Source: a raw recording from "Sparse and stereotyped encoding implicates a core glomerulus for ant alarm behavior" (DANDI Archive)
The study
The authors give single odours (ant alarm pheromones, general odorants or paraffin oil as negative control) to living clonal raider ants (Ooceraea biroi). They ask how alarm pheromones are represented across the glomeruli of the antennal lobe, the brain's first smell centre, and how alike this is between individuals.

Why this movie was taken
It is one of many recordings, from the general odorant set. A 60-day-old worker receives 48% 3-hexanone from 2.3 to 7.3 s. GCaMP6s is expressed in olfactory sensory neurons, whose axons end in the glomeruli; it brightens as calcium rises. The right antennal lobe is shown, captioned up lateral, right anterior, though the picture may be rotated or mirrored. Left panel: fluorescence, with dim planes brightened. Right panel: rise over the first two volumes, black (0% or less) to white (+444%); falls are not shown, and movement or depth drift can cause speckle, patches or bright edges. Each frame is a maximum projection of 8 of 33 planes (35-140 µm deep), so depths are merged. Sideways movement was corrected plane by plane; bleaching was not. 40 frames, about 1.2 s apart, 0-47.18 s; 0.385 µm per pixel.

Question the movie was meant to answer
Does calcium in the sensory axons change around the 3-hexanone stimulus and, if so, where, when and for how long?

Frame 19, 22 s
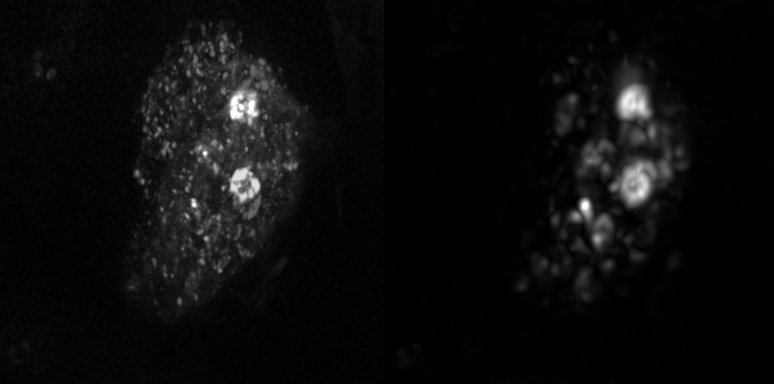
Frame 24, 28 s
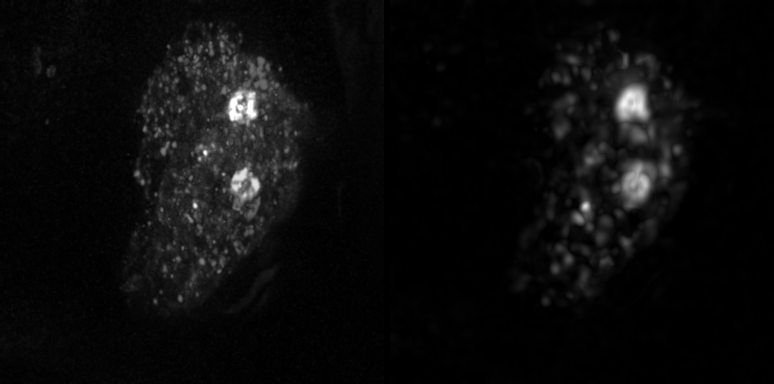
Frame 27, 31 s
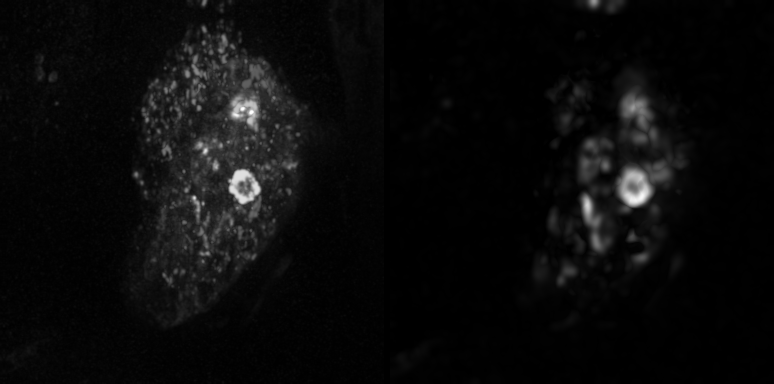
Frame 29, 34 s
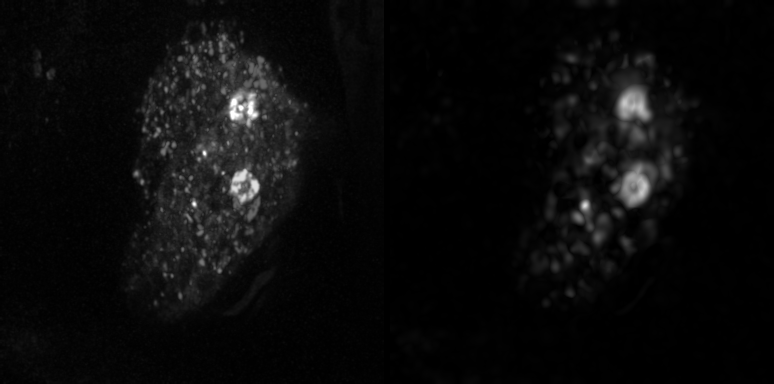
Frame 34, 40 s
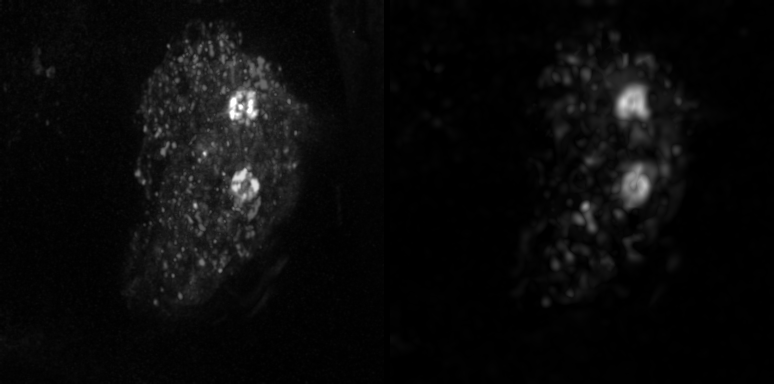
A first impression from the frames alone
Two sensory inputs stay raised almost 40 s after a 5 s odour pulse and never return to rest. Both glomeruli are still clearly raised in raw fluorescence and in the relative map at the last frame (47 s), although the pulse ended at 7.3 s. GCaMP6s decay and bleaching cannot maintain a signal this long. Calcium is therefore probably still entering the terminals or being cleared unusually slowly. Possible causes are ketone held in the air line or sensilla, slow odorant degradation, or receptor neurons that keep firing. The background does not mention such a tail, and it would make the next trial in the same ant start from a non-resting state.

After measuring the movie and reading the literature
Ant smell inputs stay active after odour stops
After a five-second puff of a strong ketone odour, calcium in some of an ant's smell-nerve endings fades only over tens of seconds, a slow tail seen in all four recordings of this odour from three ants and resembling one already described in fruit flies; why it lasts was not tested.

First, what could not be tested: whether ketone was still at the antenna, whether the neurons were firing, and the response in depth-tracked volumes. The cause of the tail is therefore open.

What is seen is a slow calcium tail in sensory axon terminals after a five-second puff of 48% 3-hexanone, in 4 of 4 recordings from three ants. The brain drifts in depth: texture in non-responding tissue falls from a correlation of 0.83 with the starting frames to 0.37. Near 31-33 s it partly returns (0.73-0.78). There the ring is still 287-291% above baseline, against 311% at 10 s. The upper responder is raised too, at 157-222%, but far below the 343% read one frame earlier in the drifted plane. Its continued climb and plateau are thus largely a change of plane. At this partial return 10 of 18 loci exceed every same-sized disc of non-responding tissue.

At the end of the clip only 3 of 18 do: upper, ring and a third locus. The other 15 cannot be told from drift. The first reader's two inputs are real, but the largest early peak belongs to the third locus, and many others decay slowly at first (median half-decay 14.5 s after offset).

The other recordings vary. In 0846, steadiest late on, 11 of 14 loci stay above the floor at 42-47 s; in 9030, 7 of 15; in the same ant's drifting second trial only 1 of 14, although 11 of 14 were above at 31-33 s. Same-ant isopropanol gives 0 of 3. It does reach 95% near the upper position late on, showing how much drift alone can produce.

Could the processing have made this? Taking the largest change among eight planes, 15 um apart, turns drift into apparent rises and hides falls, and it does shape the upper trace. It does not explain the depth-return frames or 0846. Clipping affects 2-4 loci per movie at peak, which makes tails look flatter relative to peak.

For cause, slow clearance of a very strong odour is likeliest; in 9030 the mean response peaks 7 s after nominal offset, though the other three recordings peak within about 4 s of it. Peak size does not predict decay in any of four movies, which gives no support to a simple dose account. The rival is intrinsic terminal calcium: in Drosophila, 5 s odours give 40-90 s terminal responses with a store-dependent part (PMC3226658).

The source paper could not be opened. The same group's ageing paper reports slower 3-hexanone decline in one glomerulus of old ants (PMC11265976). What remains is an ordinary new case, and a warning that late single-glomerulus traces here need depth tracking.

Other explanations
1. Intrinsic slow terminal calcium (store release or prolonged entry), about 25%. For: fly receptor-axon terminals respond for about 40-90 s to a 5 s odour, with a store-dependent part (PMC3226658). Against: no test of it here; different probe and species.
2. Receptor neurons that keep firing after odour removal, about 15%. Not separable from 1 without sensillum recording.
3. Depth drift as the whole tail, about 5%. For: main correlation falls to 0.37; upper value depends on plane; isopropanol late map reaches 91% at the 99th percentile and up to 95% within 8 px of the upper position. Against: 10/18 loci at frames 27-28; 11/14 in 0846; the upper's 284% at 42-47 s.
4. GCaMP6s kinetics, saturation or display clipping as the whole tail, about 5%. Against: loci in one animal with one indicator range from 14 to 57 s (0846); late frames are not clipped at the three loci checked.
5. Uncorrected bleaching: would lower, not raise, late signal; non-responding tissue 94 at start, 93 at end.

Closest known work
PMC11265976 (opened), nearest: same species, indicator, odour, dose and pulse; reports a slower 3-hexanone decline in PGb of old ants. Differs: age cohorts, six focal glomeruli; the passages read do not discuss a 40 s tail or residual odour. 
PMC3226658 (opened): Drosophila receptor-axon terminals, 5 s odour, responses of about 67, 40 and 90 s for three odours, with a delayed store-dependent component. Same kind of tail; differs in species, probe (GFP-aequorin) and resolution.
PMC6581506 (opened): fly glomeruli, slow decay outlasting the stimulus noted in DL1 and, at the highest dose, DM6; long stimulus.
PMC5960692 (opened): fly receptor axons have some prolonged responses, but in most glomeruli positive responses fell rapidly and reached baseline within the 20 s recording; dilute, detector-checked pulses.
PMC3499765 (opened): receptor-dependent fly dynamics with pulses up to 2 s.
LEFT AS NEW: only the count and spread of slow tails across loci within each ant for this odour, with a depth-return check.

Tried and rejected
Drift as the whole cause: not supported (10/18 loci at depth return; 11/14 in steady 0846). Peak size as predictor of decay: no significant correlation in 0 of 4 movies. Carry-over into later trials: not supported but not excluded; in both same-ant 3-hexanone movies the loci examined start without the peak contrast (centre/surround 0.76-1.16 over 8 loci; upper 2.4-2.6 at peak), yet trial order and gaps are unknown, and isopropanol has 1.41 at the upper position, which could be depth, resting brightness or carry-over. Matching loci between movies: alignment is only moderate (correlation 0.66 to isopropanol, 0.38 to 4079), so same-place comparisons are approximate. Searches for super-sustained receptor responses and odour-line adsorption gave nothing closer.

